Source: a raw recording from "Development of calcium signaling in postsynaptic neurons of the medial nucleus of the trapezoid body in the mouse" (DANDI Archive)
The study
The authors image calcium in neurons of the medial nucleus of the trapezoid body (MNTB), an auditory brainstem relay whose glycinergic neurons are each driven by a giant glutamatergic synapse, the calyx of Held. Brainstem slices come from mice aged one day to three weeks, spanning hearing onset at about day 12, and receive transmitter receptor agonists or trains of electrical stimuli.

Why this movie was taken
It is one of many recordings made to compare calcium signalling across ages; the same session has 10 and 50 Hz files. Here a slice from a male mouse at postnatal day 14 was stimulated electrically at 100 Hz; stimulus times are not stored. Widefield GCaMP fluorescence brightens as calcium rises. Left: fluorescence, fixed contrast, not corrected for bleaching. Right: dF/F against each pixel's running 40 s median after removal of a linear trend (black -1.6%, dark grey none, white +4.9%); slow or sustained changes may be suppressed. Paired light and dark edges there suggest tissue movement; horizontal bands or uniform shifts may be optical. Motion is uncorrected. Every second raw frame is shown, about 2 s apart, from 0 to 238.6 s, binned 4x4. Scale is not recorded; orientation may be rotated or mirrored. The recording was not chosen for its content and may be uneventful.

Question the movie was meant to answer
Does calcium change in MNTB neurons at this age during 100 Hz stimulation, and if so, when, where and by how much?

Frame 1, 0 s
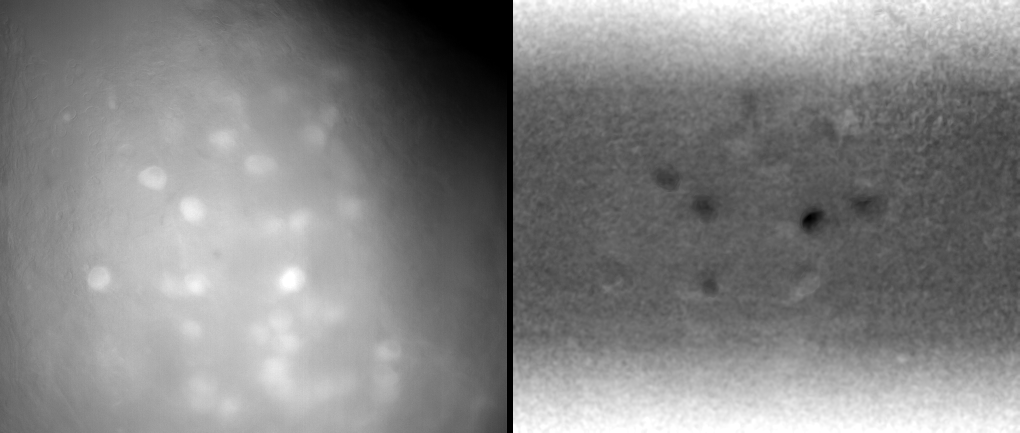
These are principal neurons of the MNTB, round glycinergic cells in a living brainstem slice, each normally driven by one calyx of Held. A presynaptic spike releases enough glutamate, acting mainly on AMPA receptors, to fire the neuron almost one-for-one, and the neuron then inhibits other auditory nuclei such as the lateral superior olive. Calcium can enter through voltage-gated channels during spikes and through NMDA or calcium-permeable AMPA receptors, with possible store release; buffers, pumps and mitochondria clear it. At P14, just after hearing onset, other work shows briefer synaptic currents and spikes and reduced NMDA receptor current, so each impulse may admit less calcium. A 100 Hz train tests whether calcium still accumulates.

Roughly two dozen labelled somata stand out from diffuse neuropil and out-of-focus fluorescence. Their unequal brightness probably mixes GCaMP expression, depth and resting calcium, so it does not identify active cells. No soma shows a clear calcium rise. About five, one strongly, sit below their own running median, so they may simply be dimmer now than shortly afterwards; calcium change, baseline correction and movement remain possible. The pale crescent at the brightest soma hints at a slight shift, and the broad bright bands cross tissue and are probably optical.

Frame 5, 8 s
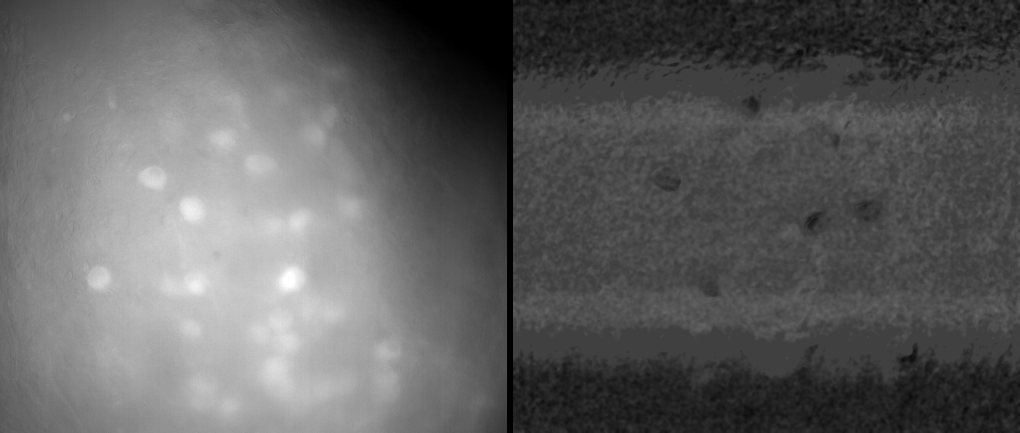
The MNTB neurons show no synchronous calcium rise over these 8 s, but a few somata brighten slowly, each at its own rate. A train that drove many calyces together would be expected to lift GCaMP in several somata within a frame or two and then decay over seconds. Instead, the neuron that began furthest below its running median gains about 1% in raw fluorescence relative to its surroundings and is still dark but weaker at 8 s, while about six others gain only 0.3 to 0.7%. A dim soma at the edge of the group remains below its median.

The slice hardly shifts until about 6 s, when most of that gain is already present, so displacement alone does not explain it. A small, cell-specific rise in resting calcium is possible, and so is a slow change of focus. The bands alternate between frames across cells and neuropil alike, so they are not neuronal signalling. Either stimulation has not started or its effect is too small to see.

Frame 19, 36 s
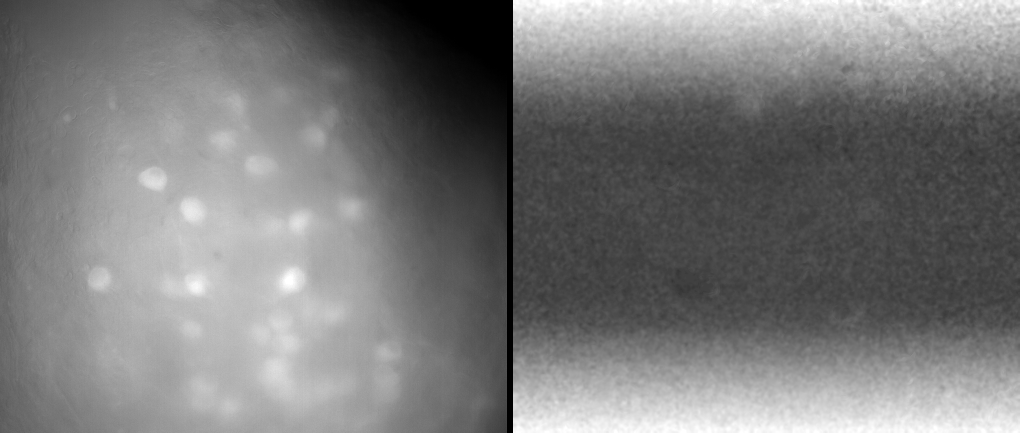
About six MNTB neurons brighten slowly between 8 and 36 s, by roughly 2 to 3% in raw fluorescence relative to the tissue around them, but no group brightens together and then decays. The neuron that was furthest below its median rises first and levels off by about 22 s, when it looks evenly bright in dF/F; its fade by 32 s is the running baseline catching up, because its raw fluorescence stays raised. The others climb on until about 36 s. Such staggered, lasting rises do not fit one train. Resting calcium could be climbing cell by cell, perhaps in stressed neurons of the slice, and the somata gain light without an obvious loss around them, which argues against simple refocusing but does not exclude it.

The slice also moves. From 10 s several somata carry paired light and dark edges, which weaken by 22 s and return around 26 s as dark patches or rims on other cells. The displacement, up to nearly a tenth of a soma diameter, first goes one way and then reverses, whereas the brightening continues through both. Evoked calcium could still be too brief for this sampling.

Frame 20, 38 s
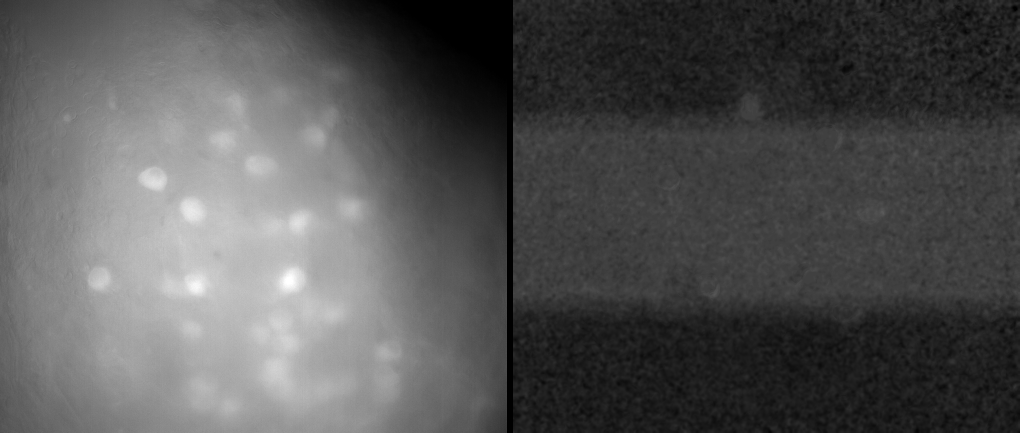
The MNTB neurons show no shared calcium rise over these 2 s, and raw somatic fluorescence is essentially unchanged. The bands swap polarity, brightening the middle of the slice and darkening neuropil and cells elsewhere together, so this is an illumination or readout effect rather than a response to the train.

One dim, blurred soma at the upper edge of the labelled group is worth following. It is faintly above its surroundings at 36 s and still so at 38 s, by about 0.5% dF/F, although the band over it has reversed. The patch fills the soma without an obvious dark partner, and the cell has been brightening gradually in raw fluorescence over the preceding frames, so it could be a small, slow calcium elevation in one neuron, but a focus change could do the same. It did not begin in this interval, so it gives no stimulus onset. The thin crescents on two brighter somata look like residual displacement, and the weak dark patch beside one of them was already present.

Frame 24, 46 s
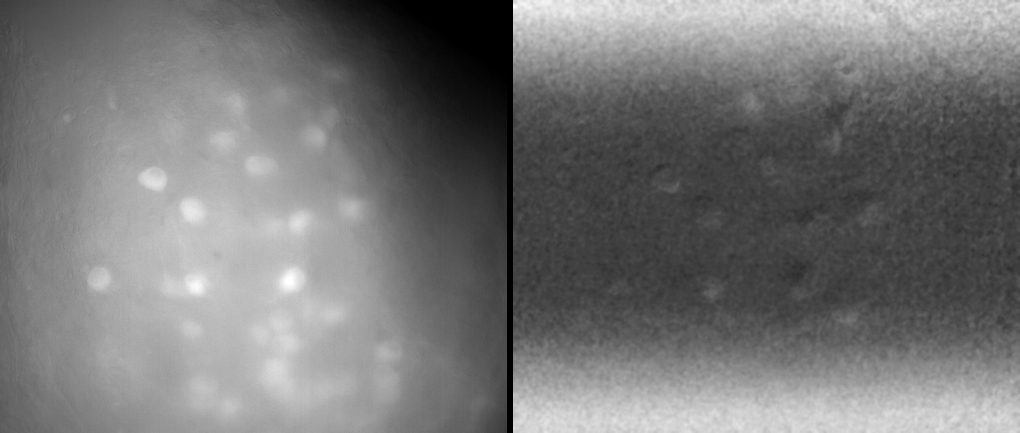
The MNTB neurons still show no clear evoked calcium transient, though at least six somata end this interval about 0.5 to 0.7% brighter in raw fluorescence than at 38 s, relative to the tissue around them. They include the right member of the bright pair and several dim somata toward the upper edge, and they climb gradually rather than together at one moment. In dF/F much of the change from 40 to 44 s is movement: rims brighten along the same side of separate somata, while dark patches deepen on the opposite side of the brightest one and beside others.

By 46 s those dark patches are weakening, and a few somata carry faint, fuller patches. One bright neuron goes from a thin rim at 38 s to a compact patch that persists, and a neighbour becomes faintly positive from 44 s. This could be the continuing slow rise of calcium in individual cells, but a focus change would look similar. The soma at the upper edge stays elevated without a clear peak, which fits slow drift better than a response to a brief train. The strong brightening at both ends of the field crosses cell-free tissue, so it is optical.

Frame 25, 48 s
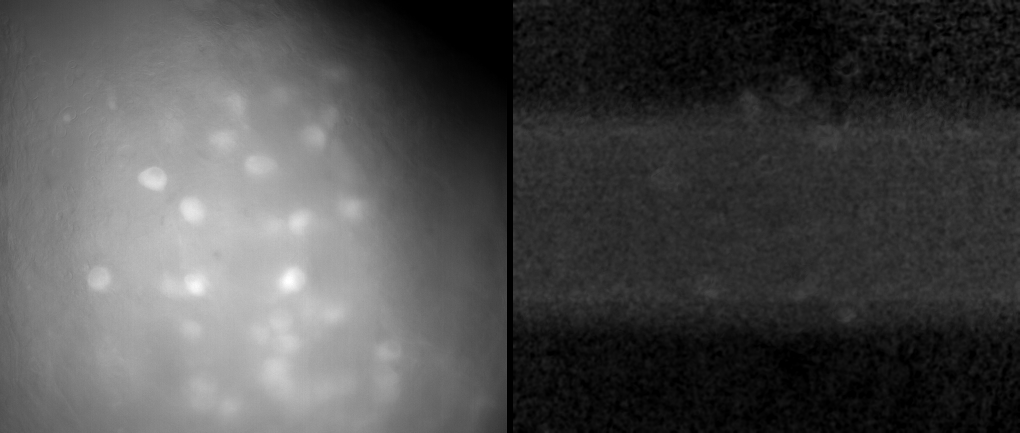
The possible shared calcium rise in the MNTB neurons does not develop into a transient. Compared with the tissue immediately around it, the bright neuron with the compact patch looks slightly weaker at 48 s than at 46 s and its neighbours are barely visible, but the slice shifts slightly between these frames and its raw fluorescence does not fall. Continuing 100 Hz drive that loaded these cells with calcium should have lifted them clearly further, so any rise here is slow and small, and a focus change remains possible. The crescent on one bright soma has also softened into a faint patch, consistent with the displacement easing.

At the upper edge of the group, the soma I have been following stays slightly positive, and a dim neighbour now shows as a faint round patch. A third shows a thin ring, which could be cytoplasmic GCaMP around a nucleus but also fits defocus. The reversed bands hamper comparison here, so I would not call this a new response.

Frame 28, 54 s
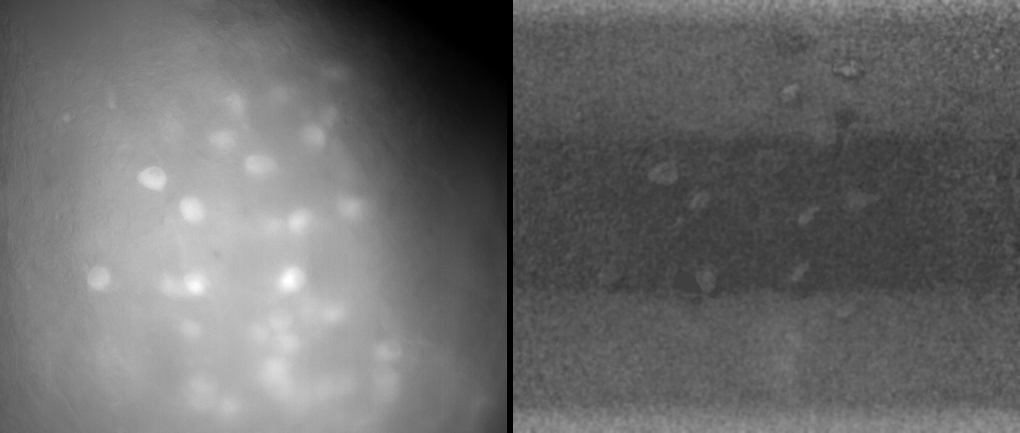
Several MNTB neurons look slightly brighter together, but most of this is the slice moving rather than calcium. At 50 s most are indistinguishable from the surrounding tissue; by 52 s a few carry faint patches, and by 54 s about seven in the middle of the group stand out, by well under 1% dF/F. Over the same frames the tissue shifts by about 2% of a soma diameter, the patches are narrow, similarly slanted and fill only part of the soma, and the raw fluorescence of most of these cells changes by 0.2% or less. A train recruiting many calyces should fill the cell bodies instead.

The left member of the bright pair behaves differently. It looks dark in dF/F yet its raw fluorescence is rising, by about 0.8% between 48 and 54 s, because a cell in the middle of a steady climb can sit below its running median. Two or three dim somata near the upper edge climb by about 0.5%. These separate, gradual rises could be resting calcium increasing in single neurons. The strong brightening at both ends of the field includes cell-free areas, so it is optical.

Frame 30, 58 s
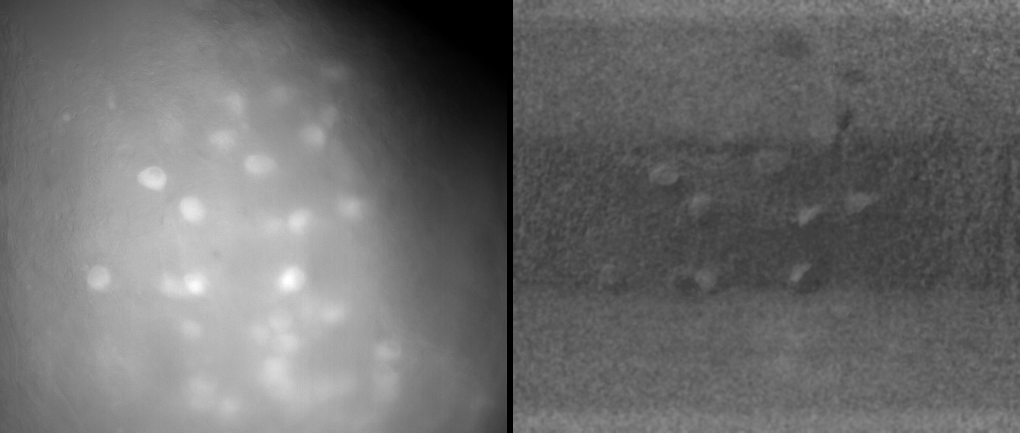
The MNTB neurons that appeared to brighten together do not show the shared decay that would have favoured a calcium transient. About seven somata in the middle of the group stay slightly positive at 56 and 58 s, and one more, a moderately bright soma above them, becomes faintly visible. Sustained firing could hold calcium up like this, but their raw fluorescence is almost flat, and in the brightest soma and a bright neighbour the signal sharpens into a narrow slanted strip. A dark partner along the opposite side of the brightest one fits a soma that has shifted sideways.

The clearest real gain is in single cells. The left member of the bright pair keeps rising in raw fluorescence, by about 0.6% over 4 s, and two dim somata near the upper edge rise by 0.3 to 0.5%, even though they lose their bright patches in dF/F and one turns slightly dark. Such slow, unshared rises do not point to a common synaptic drive. The deep darkening at both ends at 56 s spans cell-free areas and reverses within one frame, so it is optical and hides cells there.

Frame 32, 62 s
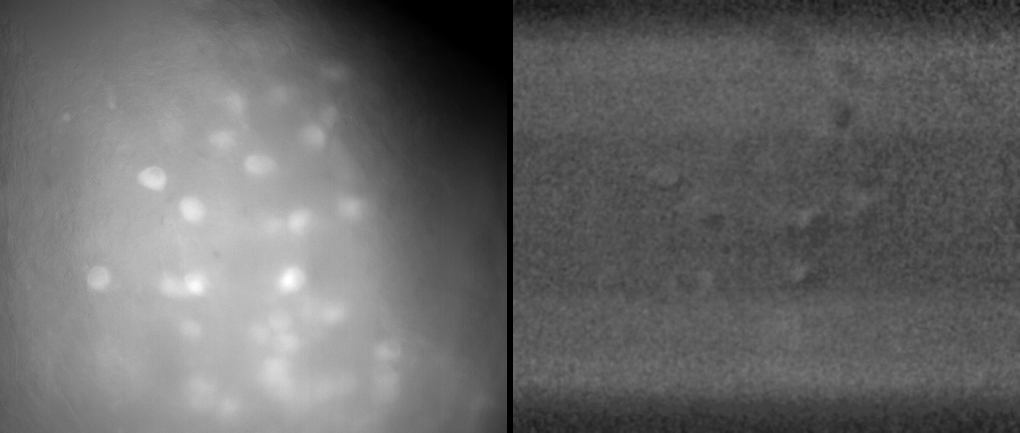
The slight brightening shared by MNTB neurons since about 54 s disappears here without a calcium fall. Roughly seven somata are still positive at 60 s, but by 62 s most have nearly merged with the surrounding tissue, leaving faint remnants on the brightest soma and a few others. Clearance by buffers and pumps after firing could make driven cells fall together, yet raw somatic fluorescence does not drop. The tissue also stays where it was, so the patches fade mainly because the running baseline now reflects the new slice position. The uneven light and dark patches left on a few somata are the remains of that earlier shift.

The left member of the bright pair continues its slow climb, gaining another 0.7% relative to its surroundings since 58 s, and the dark soma near the upper edge begins to brighten very slightly. There is still no convincing response to the train. The severe darkening at 60 s crosses cell-free areas and reverses by 62 s, so it is optical.

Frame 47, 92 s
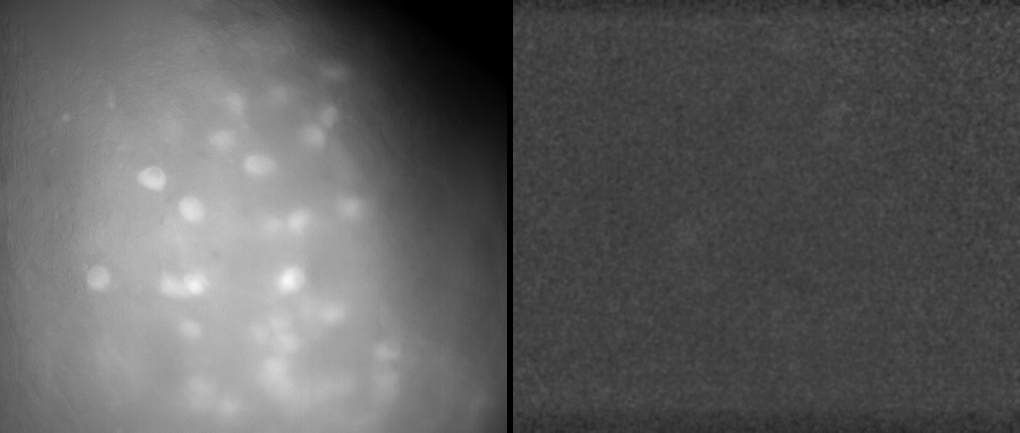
Individual MNTB neurons go on brightening one after another, with no shared calcium rise. The dark soma near the upper edge climbs steadily, by about 3% in raw fluorescence relative to its surroundings between 62 and 92 s. The left member of the bright pair levels off at about 70 to 74 s, roughly 1% above its value at 62 s. The soma just below the pair starts to climb from about 76 s and gains about 1%; its dark patch in dF/F at 76 to 82 s therefore does not mean that it lost calcium. Rises this slow and staggered could be resting calcium creeping up in single, perhaps stressed, neurons. Slow refocusing is the main alternative, although the somata gain light without visible loss around them.

At 88 s the whole slice is displaced: nearly every visible soma gains a light rim on one side and a dark rim opposite, and the tissue outside the labelled group is embossed the same way. Calcium entry should brighten the soma interiors. By 92 s the pattern has vanished and no somatic elevation follows. The cause of the jolt is unknown, and it does not mark the train.

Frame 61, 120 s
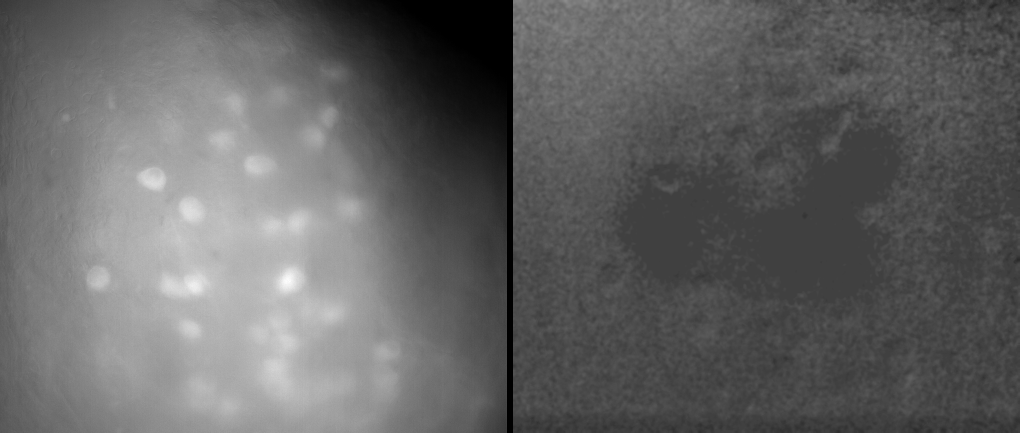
Three MNTB neurons finish slow rises, and at 120 s a faint lift begins across the whole slice. From 92 to 118 s the soma below the bright pair gains about 2% in raw fluorescence relative to its surroundings, and the upper-edge soma and a dim neuron beside a bright one in the middle of the group gain about 1% each. They rise at different times and level off rather than decay, so gradual calcium loading of single neurons, or slow refocusing, is likelier than one train.

The tissue jerks at 96 s, giving several somata paired rims, then largely settles. At 120 s raw fluorescence rises by about 0.3 to 0.8% in labelled and unlabelled tissue, somata and nearly cell-free areas alike. Neuropil calcium could contribute, but the spread into cell-free areas also points to light or scattering.

The smooth central area is not calcium-silent tissue. Its lack of noise suggests this frame supplies the running median itself, as would happen if fluorescence were drifting or stepping steadily through this moment. The centre brightens in the raw view too, so a signal there is hidden. Stimulation could be starting, but this frame alone cannot show it.

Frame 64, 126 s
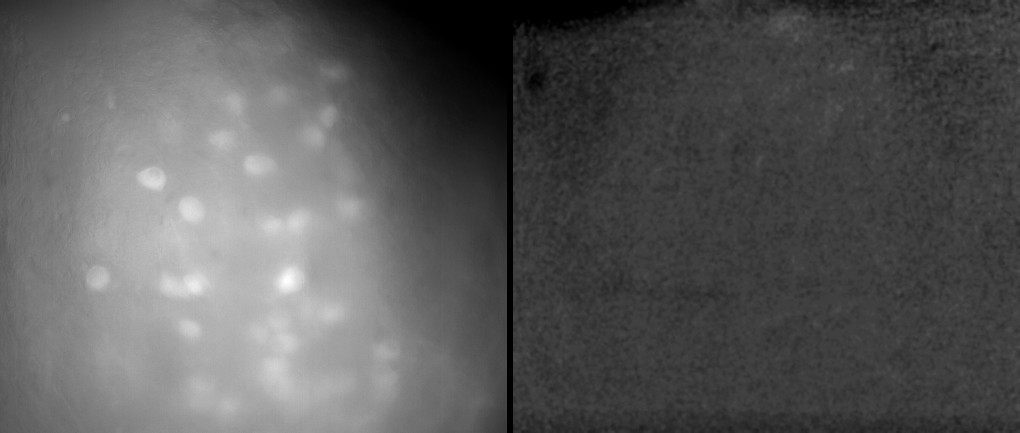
The MNTB now shows its clearest group-wide change, and this is the likeliest period of stimulation. Between 118 and 124 s raw fluorescence rises by about 2 to 2.4% in the labelled area but only about 1% in tissue beside it and in nearly cell-free areas, and much of the lift is gone by 126 s. The nucleus does not return fully: relative to the tissue beside it, it remains about 1.4% brighter than at 118 s, with the brightest soma and a dim neuron above it among the most raised. The running median hides this step; the dark patches on those two cells at 122 s fit cells still climbing, not losing calcium.

The brief lift reaches cell-free areas, so it is partly optical. In another P14 slice of this dataset stimulated at 100 Hz, a similar lift of about 6 s accompanies rises of 1 to 4% in at least a dozen somata. Here one soma at the lower edge does the same on a small scale, about 1% up at 124 s and back by 126 s. The lasting step could be calcium held up in neurons and neuropil. The slice moves little and the somata do not refocus, but one margin of the field dims by about 3% at the same moment, so an optical or mechanical change is not excluded.

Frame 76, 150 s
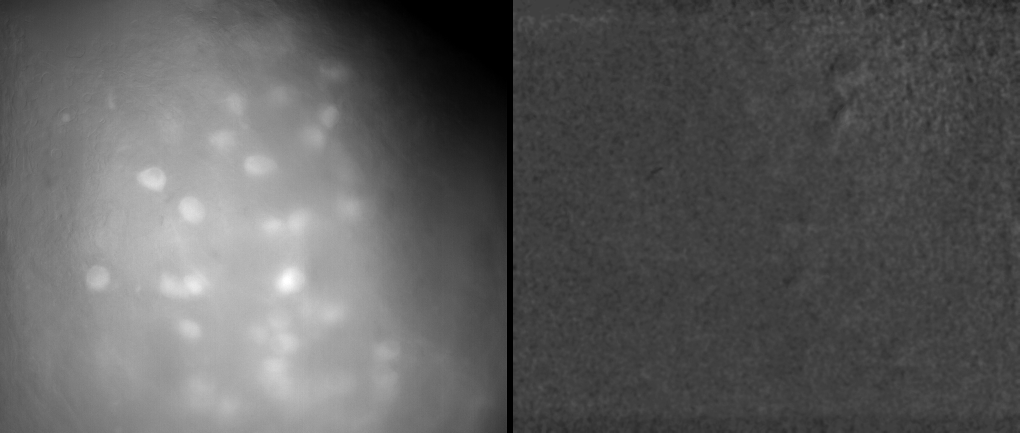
The MNTB stays raised after the lift at 120 to 124 s, so the step was not a brief flash. The labelled area holds about 1.5% above its earlier level relative to the tissue beside it, and the brightest soma and the dim neuron above it gain roughly another 0.5% before levelling off by about 138 to 150 s. In dF/F nearly every soma looks flat, because the running median has absorbed the plateau. Calcium could be held up by slow clearance or continued firing, but a plateau lasting more than 20 s is long for a brief train, and a lasting optical or mechanical change would look similar. Two somata in the cluster below the brightest one begin a faint rise of about 0.4 to 0.7%. The compact patch at the lower edge does not recur.

Tissue movement accounts for the sharp edges. At 130 s a few somata gain paired light and dark edges, which vanish by 134 s. At 150 s similar edges return, strongest on two somata near the upper edge, suggesting that the slice is deforming unevenly. The slight brightening around 142 to 146 s spans cells and cell-free areas alike, so it is probably optical.

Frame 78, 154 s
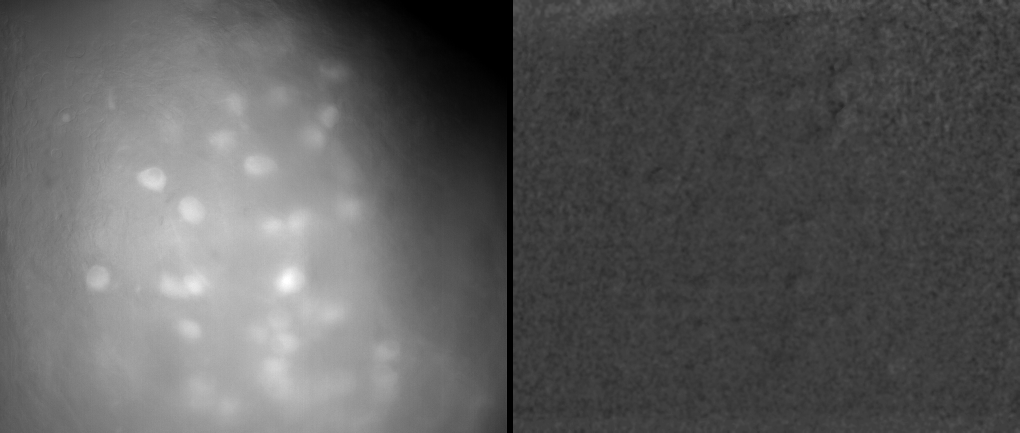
The MNTB somata show no new calcium rise; the tissue movement that was uneven at 150 s becomes a brief, more coherent shift. At 152 s at least four well-labelled somata across the middle of the group, including the brightest one, darken along the same flank, and some gain a faint light edge opposite. Calcium entry should brighten the soma interior rather than produce matching edges on separate cells. By 154 s these edges have largely gone, leaving weak dark traces beside the brightest soma and near the upper edge, and no neuron is left higher than before the shift, although the plateau in the labelled area persists in raw fluorescence. The displacement therefore leaves no calcium signal behind and gives no stimulus time.

The severe darkening at 152 s spans cells and cell-free tissue at both ends and reverses within one frame, so it is optical. It hides somata there, and a response lasting less than about 2 s in those cells could have been missed.

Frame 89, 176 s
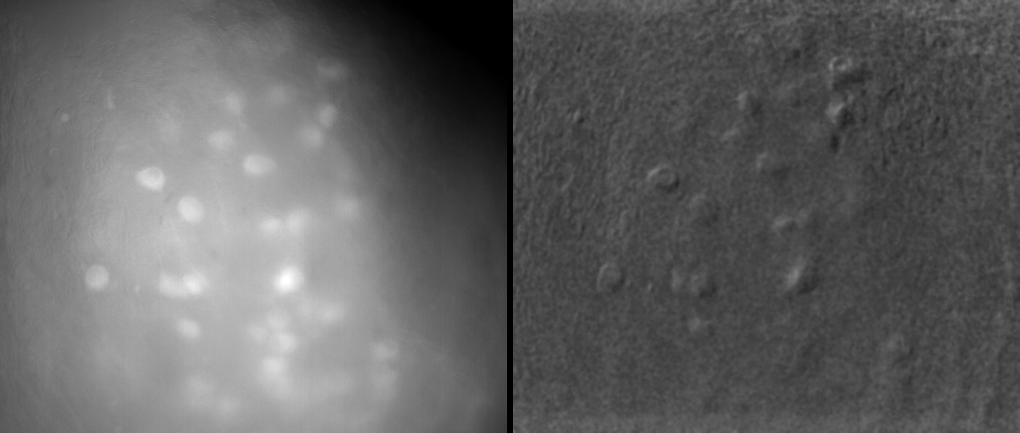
Three neighbouring MNTB neurons below the brightest soma are slowly brightening while the slice drifts. Between 154 and 176 s two of them gain about 1% each in raw fluorescence relative to their surroundings, and a third about 0.8%, mostly after 168 s. The dF/F view barely shows this because the running median follows so gradual a change. Calcium could be loading in this local group through repeated firing, injury or store release; there is no abrupt onset that would mark a train.

From 172 s the movement dominates. By 176 s most well-labelled somata carry a light upper flank and a dark opposite flank, and the raw somata have shifted by about 5% of a soma diameter, away from the dark margin of the slice, so the pattern is displacement rather than calcium filling the cytoplasm. The bright pair has fuller light patches with weaker dark partners, but the brightest soma is clearly split into light and dark halves. The persistence over 4 s suggests tissue drifting to a new position, for an unknown reason, and a sub-percent response could be hidden beneath it.

